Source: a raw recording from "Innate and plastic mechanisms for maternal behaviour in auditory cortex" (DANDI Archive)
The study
Virgin female mice can learn to retrieve isolated pups while co-housed with a mother and litter. The authors image calcium in auditory cortex neurons during tones, recorded pup distress calls and calls morphed in tempo, to ask how much call sensitivity is innate and how experience and oxytocin shape it.

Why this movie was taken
It is one of many recordings from virgins that heard slowed calls during co-housing while halorhodopsin inhibited their oxytocin neurons; imaging was 24 h after first retrieval. That inhibition belongs to the earlier co-housing, not this clip. Here prototypical calls (the most common interval between syllables) were played; the session name appears to list calls j8a, j5b and j6b. Sound times are not stored. In vivo two-photon imaging, one grey panel: synapsin-driven GCaMP6f in neurons, brighter as calcium rises with firing. The clip lasts 59.14 s (232 frames, about 3.9 per s), cut from raw frames 91-324 of 1220. Each frame is a 3-frame running mean (0.8 s), lightly smoothed, with fixed contrast and gamma 0.7, enlarged 1.5-fold. Motion and bleaching are uncorrected; scale is unknown; the picture may be rotated or mirrored. The excerpt was not chosen for content and may be uneventful.

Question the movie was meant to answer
Which neurons, if any, change brightness while prototypical pup calls are played, when, and how strongly?

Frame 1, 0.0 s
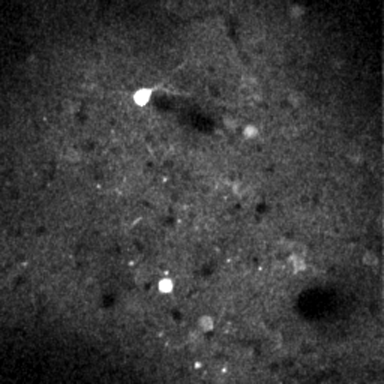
This is a patch of auditory cortex in a mouse that learned to retrieve pups, where excitatory and inhibitory neurons can both carry GCaMP6f because the synapsin promoter is active in neurons generally. When a neuron fires, calcium enters through voltage-gated channels, binds the sensor and brightens it; with GCaMP6f the glow typically outlasts the spikes by a few hundred milliseconds. Pup calls reach these cells through the thalamus and local circuits, and the recording asks which of them respond to prototypical syllable timing.

At this moment most of the tissue looks quiet: a diffuse neuropil of fine axons and dendrites fills the field, and only a few somata stand out. One teardrop-shaped neuron shines strongly enough to reveal thin, branching processes, and a compact round body lower down is equally bright. Either could be firing, but high resting calcium, heavy expression or sensor filling the nucleus would look the same in one frame, and display saturation could hide further rises. A few dimmer somata have more room to brighten. Small bright puncta may be boutons, cut neurites or autofluorescent granules. The large dark areas are probably blood vessels, whose blood lacks sensor and absorbs light; smaller holes may be capillaries or unlabelled cells.

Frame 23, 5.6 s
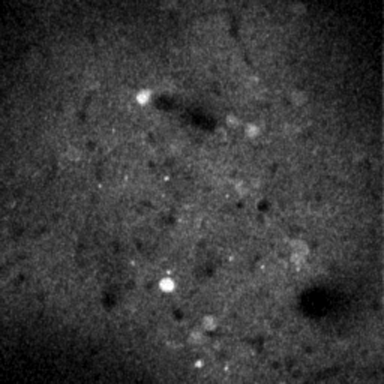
A neuron beside the large vessel fires what is probably a brief burst. Its soma and one tapering process, likely a dendrite, light up together between 0.5 and 1.3 s, when the soma is more than tenfold above its surroundings' starting contrast. Half of that rise is lost in about a second as pumps and buffering clear the calcium, and roughly a third is left at 2.8 s; a weak glow persists past 3.8 s. Its dark centre shows sensor excluded from the nucleus, as in a healthy cell. A short neurite segment and a punctum near the compact round body flare by 0.5 s, before this soma has risen, so they probably belong to another cell.

The teardrop neuron declines more slowly: its processes disappear and its soma dims by 5.6 s. This favours earlier activity winding down over simply heavy expression, although a small focal shift could contribute. The compact round body stays bright apart from a dip near 3.8 s that other somata share, arguing against general bleaching. Most other somata stay quiet, so activity is sparse. Without sound times, neither change can be tied to a call.

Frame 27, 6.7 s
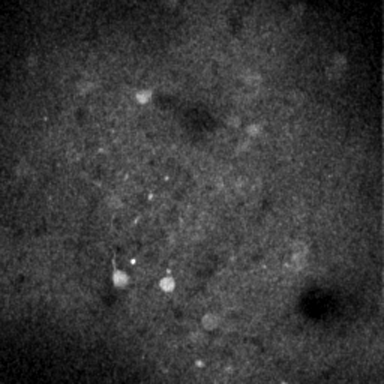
The tissue most likely moves along the imaging axis here, bringing a slightly different layer of cortex into focus. Between 6.4 and 6.7 s a soma with a thin process, probably a dendrite, appears beside the compact round body where no cell was visible. Such an abrupt onset could be a burst, but firing would not make the dark vessel near the teardrop neuron blur and pale or small unlabelled holes fill in, as they do now. The compact body and teardrop neuron dim together, while faint somata emerge elsewhere. The animal's movement is a plausible cause.

The punctum near the compact body that flared at 0.5 s, with a short neurite segment above it, brightens again by 6.1 s, while the holes are still sharp, so this is more likely local activity than the start of the shift. The new neuron could also be active, but this frame cannot show it. Most of the teardrop neuron's earlier fall came while vessels and holes held steady, so fading calcium remains its best reading; only the sudden drop at 6.7 s belongs to the motion. No call response can be inferred.

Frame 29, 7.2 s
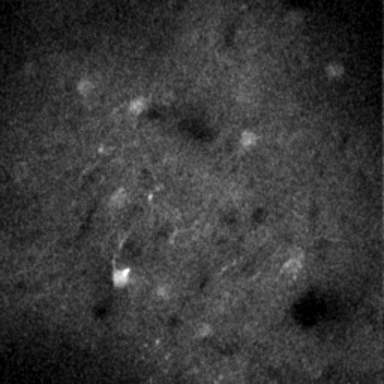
The cortex is still moving under the objective, and a sideways drift now adds to the change in depth. Between 6.7 and 7.2 s the large vessel, the upper vessel and several somata beside them shift together in roughly the same direction. At 6.9 s some somata look doubled because averaging overlays their old and new positions. The compact round body dims sharply and leaves only a faint, displaced trace, so the focal plane has probably left most of it.

Other somata, fine branching neurites and small dark holes sharpen at the same time, which fits a different layer settling into focus better than synchronous firing. The soma that appeared earlier barely shifts, yet it gains a bright corner and a clearer process as the neighbouring punctum disappears. That corner may be the displaced punctum overlaid on the cell or a dendrite base coming into focus, though added calcium is possible. No brightness change here can safely be read as a call response.

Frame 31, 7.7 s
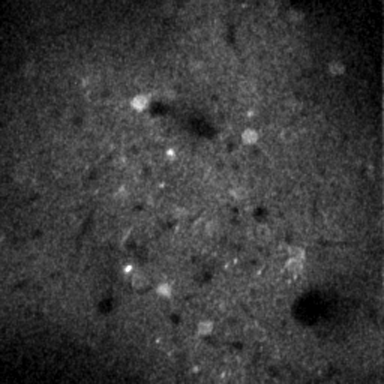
The cortex is sliding back toward its earlier position, so the set of neurons in focus keeps changing and their firing has not obviously done so. The soma with the thin process is gone by 7.4 s, having shown for only about three frames. That is the length of the running average, so one raw frame crossing its depth could explain it. A burst that bright would probably fade over longer, so I now think it was mostly motion. The bright corner I noted outlasts the soma as a small oval spot, displaced from the neighbouring punctum's old place by about as much as the vessels are. It is therefore probably that same punctum carried along with the tissue, perhaps with raised calcium.

The somata beside the upper vessel sharpen, two in the lower tissue become clearer, and a faint ring-shaped soma emerges next to the spot, while one soma at the edge of the field fades. Small dark holes, probably capillaries or unlabelled cells, also sharpen, which calcium cannot explain. A compact spot appears abruptly below the upper vessel at 7.7 s; it could be a local calcium rise or a neurite newly in focus. No call response can be assigned.

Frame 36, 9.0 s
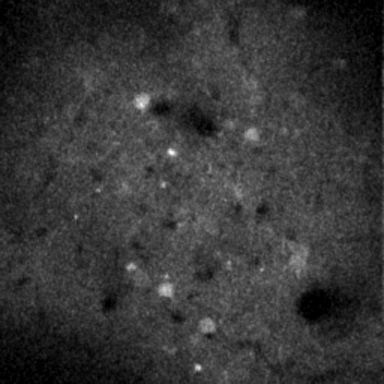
The cortex keeps easing back toward where it lay before the jolt, both sideways and in depth, and different cells and processes come in and out of focus; I see no clear firing event. The large vessel and nearby somata move back together, while the fine neurite segments in the middle of the tissue lose definition by 8.7 s. A ring-shaped soma, its nucleus free of sensor, shows beside the upper vessel around 8.2 to 8.4 s and then fades. Two puncta near it peak in the same period and are weak by 9.0 s, which fits a moving plane as well as brief bouton activity.

The spot below the upper vessel brightens to about 8.2 s, stays bright, then becomes oblique in shape. The shape change favours a neurite or small process cut at changing depth, but its quick rise and slower fall also suit a calcium rise, so I would leave both open. The spot beside the faint soma dims and broadens between 8.4 and 8.7 s, also like defocus. Two lower somata remain clearly visible, so not everything is fading. No call response can be assigned.

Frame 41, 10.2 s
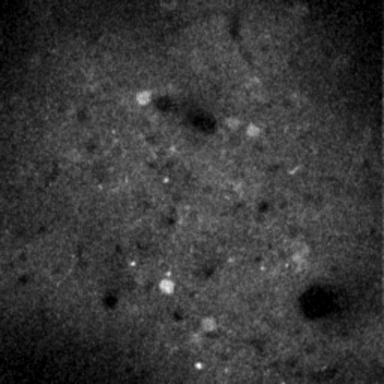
The cortex is nearly back at its depth before the jolt, which restores several cells together and lets their calcium be compared with earlier. The brighter lower soma, which by position is the compact round body, becomes brighter and crisper from about 9.5 s, at the same moment as a faint soma at the end of the upper vessel returns; shared refocusing explains that better than new firing. Once restored, it and the teardrop neuron beside the vessel are both about a third dimmer than just before the jolt, so calcium has probably gone on falling in both, although a small difference in depth could contribute.

The oblique spot below the upper vessel becomes compact by 9.5 s and almost vanishes by 10.2 s; falling calcium or a neurite leaving the plane would both fit. The punctum near the lower soma tightens again and the large vessel's outline becomes rounder, supporting my earlier reading that this punctum had only defocused. A short neurite segment on the side toward the large vessel appears only at 10.2 s; it may be a local calcium rise or a process newly in plane. No call response can be assigned.

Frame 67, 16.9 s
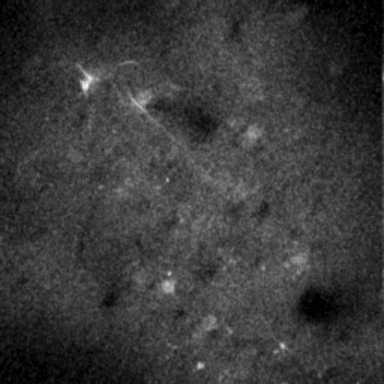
An angular neuron near the upper vessel fires, and only afterwards does the cortex jolt. The cortex is nearly still, with little firing, until 15.9 s. Between 16.1 and 16.6 s the cell's branching processes and a longest process, running past the soma beside the vessel toward the middle of the tissue, light up together. Both vessels, the small dark holes and the established somata stay sharp and unchanged during those frames, so calcium entry explains the onset better than focus. The long process may be this neuron's dendrite or axon, since both rise at once, but no junction is visible. At 16.9 s the vessels blur, holes fill in and other somata dim together as the plane moves, probably bringing more of the angular soma into view. The teardrop neuron is still in its own place beside the vessel, so this is a different cell.

The lower soma stays bright from 10.2 to 15.9 s apart from a focal dip near 12 s, which fits focus or high resting calcium better than a brief burst. The short neurite segment peaks near 10.7 s and is almost gone by 12.5 s while nearby vessels and holes mostly hold, so a local calcium rise is likely. No call response can be assigned.

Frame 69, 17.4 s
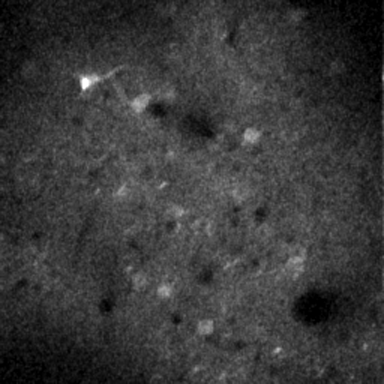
The angular neuron's calcium is near its peak while the cortex is still displaced by the jolt, so its burst and the change of depth are seen together. Between 16.9 and 17.4 s its soma becomes fuller and brighter. Because its processes had already lit up before the tissue moved, the glow is probably the burst seen through a slice that now includes more of the soma. Its curved process, separate from the soma at 16.9 s, now joins it and is probably a dendrite slanting through depth, while the opposite process is lost.

The long process crossing the soma beside the upper vessel fades within the span of the running average. Leaving the plane and clearing its own calcium would both fit, and since it began with the angular neuron, a link between them remains plausible. The upper vessel separates into two darker pockets, small unlabelled holes reopen, and the soma beside that vessel regains a crisp outline as the plane begins to recover. Short neurite segments sharpen in the middle tissue, probably through focus. No call response can be assigned.

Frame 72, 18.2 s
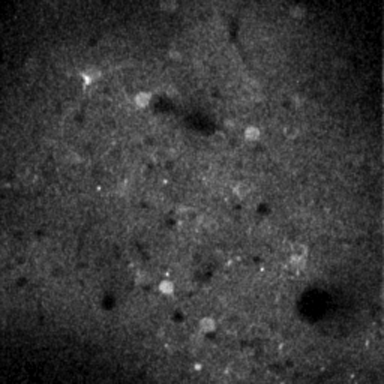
The cortex is settling into a sharper, steadier plane, and this explains most of the change better than new firing does. Two short streaks in the middle tissue contract into round puncta by 17.9 to 18.2 s. Their slant roughly matched the direction of tissue drift, so the "neurite segments" I described at 17.4 s were probably small spots, perhaps boutons or cross-cut neurites, smeared by motion during averaging.

The angular neuron's soma loses nearly half its glow and its curved dendrite fades, while a short process emerges on its lower side by 17.9 s. Calcium clearing after the burst would dim the cell at about this rate, but one process appearing as another is lost also points to a different slice through it.

The somata beside the upper vessel and in the lower tissue become rounder and brighter as dark holes sharpen, and a faint ring-shaped soma appears beyond the upper vessel. The upper of the two lower somata brightens most, but it only regains the level it had before the jolt, so no added calcium is needed. No call response can be assigned.

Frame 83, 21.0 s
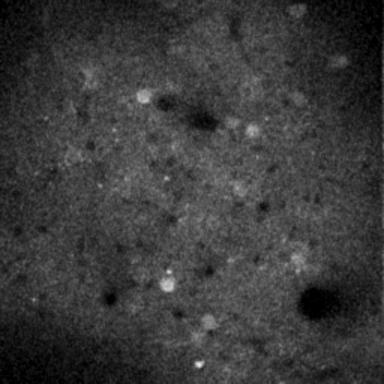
The cortex is still creeping through the focal plane, with a small shared sideways step after about 20.0 s, so most cells change because a different slice is being viewed. The angular neuron shows this best: it dims by 19.2 s, returns as a rounder soma at 19.5 to 20.0 s, then dissolves into a diffuse patch by 20.5 s. Clearing calcium alone would not reshape the cell, although its activity may also be falling.

The soma beside the upper vessel is a possible exception. It brightens at 19.2 to 19.5 s with a faint process at its edge, then becomes compact again. A brief burst could do this, but the changing outline fits depth motion too. Short neurite segments in the middle tissue peak at 20.5 s and are gone by 21.0 s, while a far soma beyond the upper vessel emerges. Either could be active, but neurites and somata swapping in and out also fits motion. No call response can be assigned.

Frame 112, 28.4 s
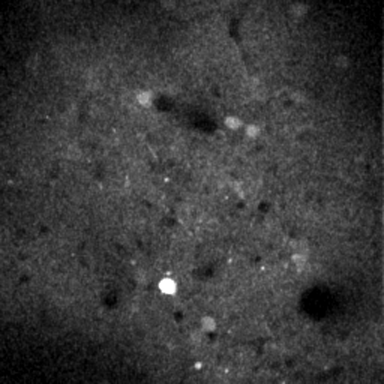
Two neurons now fire strongly, giving the clearest calcium signals so far. Between 25.9 and 27.1 s the upper of the two lower somata floods to display saturation, and thin processes, probably dendrites, light up from it toward the middle tissue. Over the same interval a faint soma at the end of the upper vessel brightens several-fold. Vessels, dark holes and the somata next to each cell barely change, so a focal shift cannot explain this.

By 28.4 s the fine processes have faded and the vessel-side soma has partly dimmed, while the lower soma is still saturated. Thin neurites probably clear calcium faster because of their high surface-to-volume ratio; the lower cell may have fired longer, although saturation hides any early decline. Its earlier, much smaller brightening was probably mostly focus.

Near-coincident firing suggests shared input, perhaps a call or a change in arousal, but without sound times neither can be assigned.

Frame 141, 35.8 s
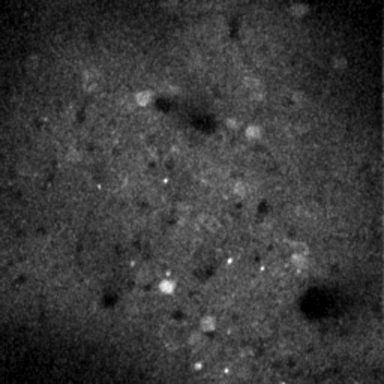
The lower neuron's calcium falls slowly after its strong burst, while its vessel-side partner recovers much sooner. The partner is mostly dim by 31.0 s, but the lower soma stays near saturation until about then and fades gradually to 35.8 s, still bright. In other work GCaMP6f usually decays within about a second after brief firing, so this cell probably kept firing at a falling rate or had a large calcium load to clear. Their near-coincident start therefore did not lead to equal durations.

At 31.0 s two puncta flanking the lower soma, and a short neurite segment above one of them, brighten while the vessels and nearby somata stay put. They could be boutons or dendritic pieces with local calcium rises. The segment is gone by 32.3 s and one punctum fades by 33.3 s, but the other stays bright to the end, so a small depth shift may contribute. Faint ring-shaped somata becoming clearer at 35.8 s probably reflect such drift. No call response can be assigned.

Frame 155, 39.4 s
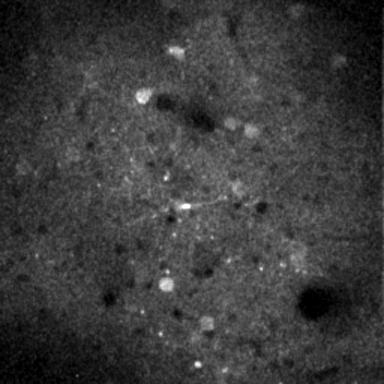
The soma at the near end of the upper vessel fires; it lies opposite the earlier partner and by position is the teardrop neuron of the opening. It brightens nearly threefold between 37.6 and 38.7 s, showing a bright rim of cytoplasm around a dimmer nucleus, and has begun to dim by 39.4 s. The two somata at the vessel's far end do not brighten with it, so calcium entry fits better than focus. The partner, the inner soma of that pair, makes a smaller rise around 37.1 s and fades again, perhaps a weak second burst.

From 37.6 to 38.1 s puncta smear and small dark holes soften slightly, then reopen, so a small shift occurs, and a short bright process beside one hole comes and goes. From 38.7 to 39.4 s the holes are fully sharp, yet two further cells rise together. One is an oval swelling with a long thin neurite, probably a small bipolar soma. The other is an angular cell beyond the vessel, in a different place from the angular neuron at 16.9 s. With resident somata steady, near-coincident firing is the better reading, though a thin change in depth cannot be excluded. The lower soma keeps fading slowly. No call response can be assigned.

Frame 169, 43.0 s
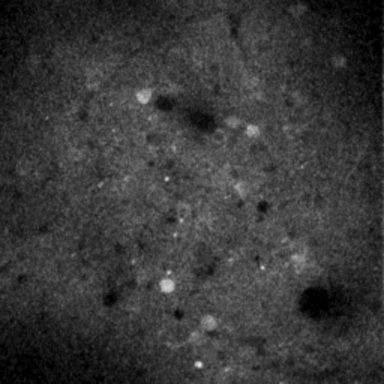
The two cells that rose together in the last interval now fade together, and calcium clearing after a burst explains this better than focus. Their brightness halves in about 1 to 1.5 s, a rate like that of the neuron beside the large vessel after its burst. The vessels, small holes and resident somata change little; only a slight sideways sway near 40 s could contribute. The long neurite is mostly lost by 39.9 s while its oval swelling is still bright, as expected if a thin process clears calcium before a soma. The swelling then becomes a dim patch by 41.2 s, and the angular cell beyond the upper vessel drops sharply by 40.7 s.

A faint ring-shaped soma emerges near the swelling's former position by 43.0 s, and another clears at the vessel's lower edge from about 41.7 s. Both look like quiet neurons with sensor-free nuclei, so some small depth change is likely as well. The first could be the swelling's own soma or a different cell.

The soma at the vessel's near end dims gradually without changing position, consistent with calcium recovering after it fired. The lower soma stays bright, its slow decline no longer obvious. No call response can be assigned.

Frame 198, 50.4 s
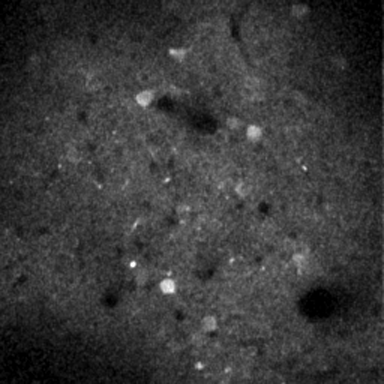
A neuron at the upper vessel's far end fires strongly: the outer soma of the pair there, beside the earlier partner. It triples to display saturation between 44.5 and 45.3 s. Branching neurites, probably its dendrites, light up from it toward the middle tissue, with another stretch farther out, and are gone by 45.6 s. The partner beside it and the vessel hardly change, so calcium entry explains this far better than focus. The soma then declines but stays above its starting level at 50.4 s.

Between 46.1 and 46.6 s several other cells flare together: an angular cell with a tapering process on the vessel's edge, the angular soma beyond the vessel, the angular neuron of 16.9 s with the same long process, and more weakly the oval swelling of 39.4 s. Small holes stay sharp and the tissue barely moves, so this is probably near-coincident firing. The lower neuron rises by about a third by 47.4 s, and the persistent punctum of 31.0 s brightens again. Shared input could recruit them, but the near-end neuron stays quiet then.

Around 49.9 s the near-end soma makes a small rise and the soma beyond the vessel returns. By 50.4 s a punctum near the lower neuron shines with a segment above it, resembling the 31.0 s pattern. No call response can be assigned.

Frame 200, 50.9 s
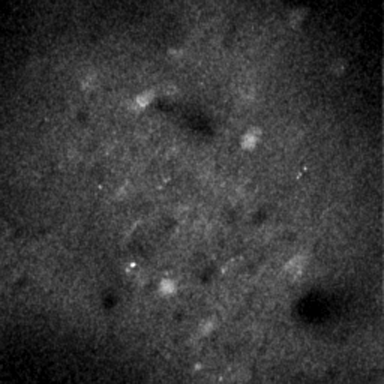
The cortex jerks sideways under the objective and probably changes depth too, so nothing in this half second can be read as firing. The outer soma at the upper vessel's far end looks doubled at 50.7 s and sits displaced by 50.9 s, while the large vessel shifts the same general way. A single punctum beyond it becomes two and then three evenly spaced dots along that direction. These are most likely one bouton or neurite captured at successive positions in the running average, so tissue is still moving across consecutive raw frames.

The lower neuron loses its crisp edge and dims, the angular soma beyond the upper vessel almost vanishes, and small unlabelled holes fill in. Averaging over displaced positions explains part of this, but a depth change fits the widespread blurring, whereas calcium clearing cannot fill dark holes. The outer soma's calcium may still be raised after its burst, but its decline cannot be measured here. No call response can be assigned.

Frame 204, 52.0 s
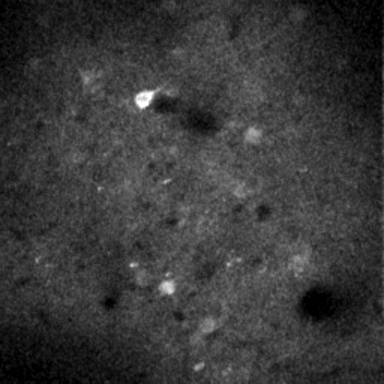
The neuron at the upper vessel's near end, which also fired at 38 s, fires strongly again as the cortex settles from its jolt. From 51.2 to 51.5 s its cytoplasm brightens into a ring around a dimmer nucleus, and a thin process, probably a dendrite, lights up along the vessel's edge. The soma's bright rim reaches display saturation by 51.7 s and remains there at 52.0 s, while the process has begun to soften. Refocusing probably helps early on, because small unlabelled holes sharpen too. However, no other soma gains nearly as much, and the similar jolt at 16.9 s did not brighten this cell in this way. A fresh calcium rise is therefore the better reading.

The outer soma at the vessel's far end dims, while the lower neuron becomes crisper; either could reflect a new depth. Separated dots contract into single puncta by 51.5 to 51.7 s, supporting the motion explanation, then some smear slightly again at 52.0 s. No call response can be assigned.

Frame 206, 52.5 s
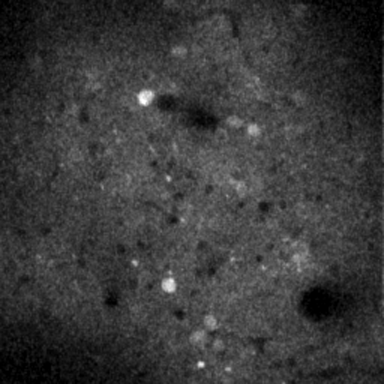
The near-end neuron keeps its calcium high while the cortex returns close to the depth it held before the jolt. It stays bright but loses its process by 52.5 s, and its ring of cytoplasm around a dimmer nucleus becomes a smaller, filled disc. Falling calcium could dim the thin dendrite first, but it would not readily fill in the nucleus; a slice above or below it would. Even so, with the familiar holes and somata back in view, the cell is about twice as bright as it was at 47 to 49 s, which depth alone does not explain. The burst I read at 52.0 s therefore stands, although its size during the jolt is uncertain.

Refocusing explains most of the other changes. Small unlabelled holes multiply and sharpen between 52.0 and 52.5 s. Three faint somata become clear below the lower neuron, and the earlier partner reappears between the upper vessel and the outer far-end soma, while the angular cell of 16.9 s fades. Oblique streaks contract into round puncta as motion within the average subsides. The lower neuron becomes rounder and crisper, probably also through focus. No call response can be assigned.

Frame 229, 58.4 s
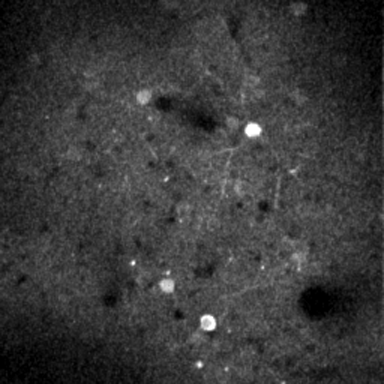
Two neurons fire strongly after about five quiet seconds. Between 57.6 and 58.4 s the outer soma at the upper vessel's far end rises to display saturation. The soma just below the lower neuron becomes a bright ring of cytoplasm around a dimmer nucleus. Vessels, unlabelled holes and neighbouring somata hold their places and sharpness, so calcium entry explains both far better than refocusing.

Thin branching neurites light up close to the outer soma and lead into the middle tissue, with a beaded stretch farther out. They take the same course as during this cell's burst at 45 s, so they are probably its own dendrites filling with calcium. A longer process appears between the second cell and the large vessel, but I cannot assign it, and a small bright segment beside the beaded stretch rises slightly earlier and may belong to another cell.

The pair that rose at 27 s does not join: the lower neuron and the partner barely change. The near-end neuron fades slowly from 52.5 s in a mostly stable plane, as expected if its calcium had been raised by a real burst. Near-coincident firing in a different pair suggests shared input, perhaps a call or arousal, but without sound times neither can be assigned.

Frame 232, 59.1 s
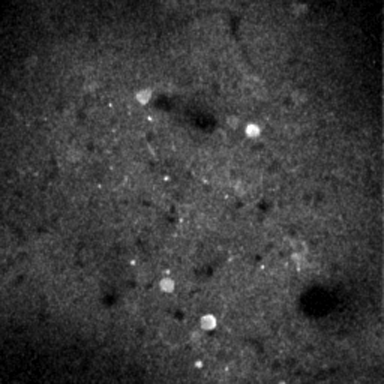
The two neurons that fired are beginning to recover, while a slight change in focal depth adds to what is seen. The outer far-end soma leaves uniform saturation and looks smaller by 58.9 to 59.1 s but is still very bright. The neurites beside it weaken by 58.6 s and are essentially gone by 58.9 s, as is the longer process near the large vessel. Thin dendrites probably clear calcium faster than somata, as I suggested at 28.4 s. The loss falls within the running average, so one raw frame at their depth could look similar. However, the same branches lit and faded with this cell's burst at 45 s, so calcium is the better reading.

The second cell's bright ring dims unevenly and its dimmer nucleus becomes less distinct. The near-end neuron turns from round to angular as puncta appear near it, and small holes change shape, all fitting a new slice. The lower neuron barely changes. The clip ends before either burst fully decays, and no call response can be assigned.

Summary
Most auditory cortex neurons stay quiet while a few fire in strong bursts, some alone and some together, whose calcium entry brightens GCaMP6f. A cell beside the large vessel fires at 1.3 s. An angular neuron near the upper vessel fires from 16.1 s, just before a jolt. Around 27 s the lower neuron and its partner, the inner soma at the upper vessel's far end, rise together; the partner recovers within seconds, the lower neuron takes more than eight. The near-end neuron fires at 38 s and again at 51.5 s. Two more cells rise together near 39.4 s. The outer far-end soma, next to the partner, fires at 45 s and 58 s, the second time with the cell below the lower neuron. Four cells flare together at 46.6 s. Cortical jolts near 6.7, 16.9 and 50.7 s change which cells are in focus, and each time the tissue returns close to its former depth.

By position, the opening teardrop neuron is the near-end neuron and the compact body is the lower neuron. Both had largely faded before or after the first jolt in matching planes, so falling calcium was probably the main cause.

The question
The movie answers this partly: it shows which neurons brightened and roughly when, but not whether calls caused it. The clearest rises are the cell beside the large vessel (0.5-1.3 s), the lower neuron and partner (25.9-27.1 s), the near-end neuron (37.6-38.7 s), and the outer far-end soma (44.5-45.3 s), then again with the cell below the lower neuron (57.6-58.4 s), because vessels and neighbours stayed put. The angular neuron's onset (16.1-16.6 s) and the group at 46.1-46.6 s are probable, since small holes stayed sharp. The near-end rise at 51.5 s overlaps motion but persists afterwards at twice the earlier level. Several bursts reached display saturation, so their strength can only be called large. Running averages blur onset by almost a second. Without sound times, calls, spontaneous firing and arousal cannot be separated, and missing responses cannot be interpreted.

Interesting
1. Neurons fire in changing company: lower neuron with partner at 27 s, the outer soma alone at 45 s, at least four others at 46.6 s, then the outer soma with a new companion at 58 s. The oval swelling and the angular soma beyond the vessel rise together twice, at 39.4 and 46.6 s. This could mean flexible ensembles with shared input, or coincidence. Confidence is low with so few events. Motion-corrected traces from the full recording, aligned to sounds and compared with time-shuffled data, would test it.

2. The lower neuron's calcium falls unusually slowly after 27 s, and in another clip of the same field it again holds bright for about 20 s and falls slowly. Sustained firing could explain this; so could heavy sensor expression, which in other work fills nuclei and distorts calcium dynamics (PMC9699699). Its soma often looks filled, but at 26.1 s it shows a bright rim, which weakens that idea. I am fairly sure of the slow decay but unsure of its cause. Targeted electrical recording and a depth stack would separate these.

3. The abrupt jolts suggest animal movement, and locomotion changes both ongoing and sound-evoked auditory cortex activity in other mice (PMC10499203). The angular neuron's burst begins about half a second before one jolt, so it might relate to movement. Movement is probable; any effect on firing is a guess. Simultaneous video, pupil tracking and a calcium-insensitive reference label would test both.

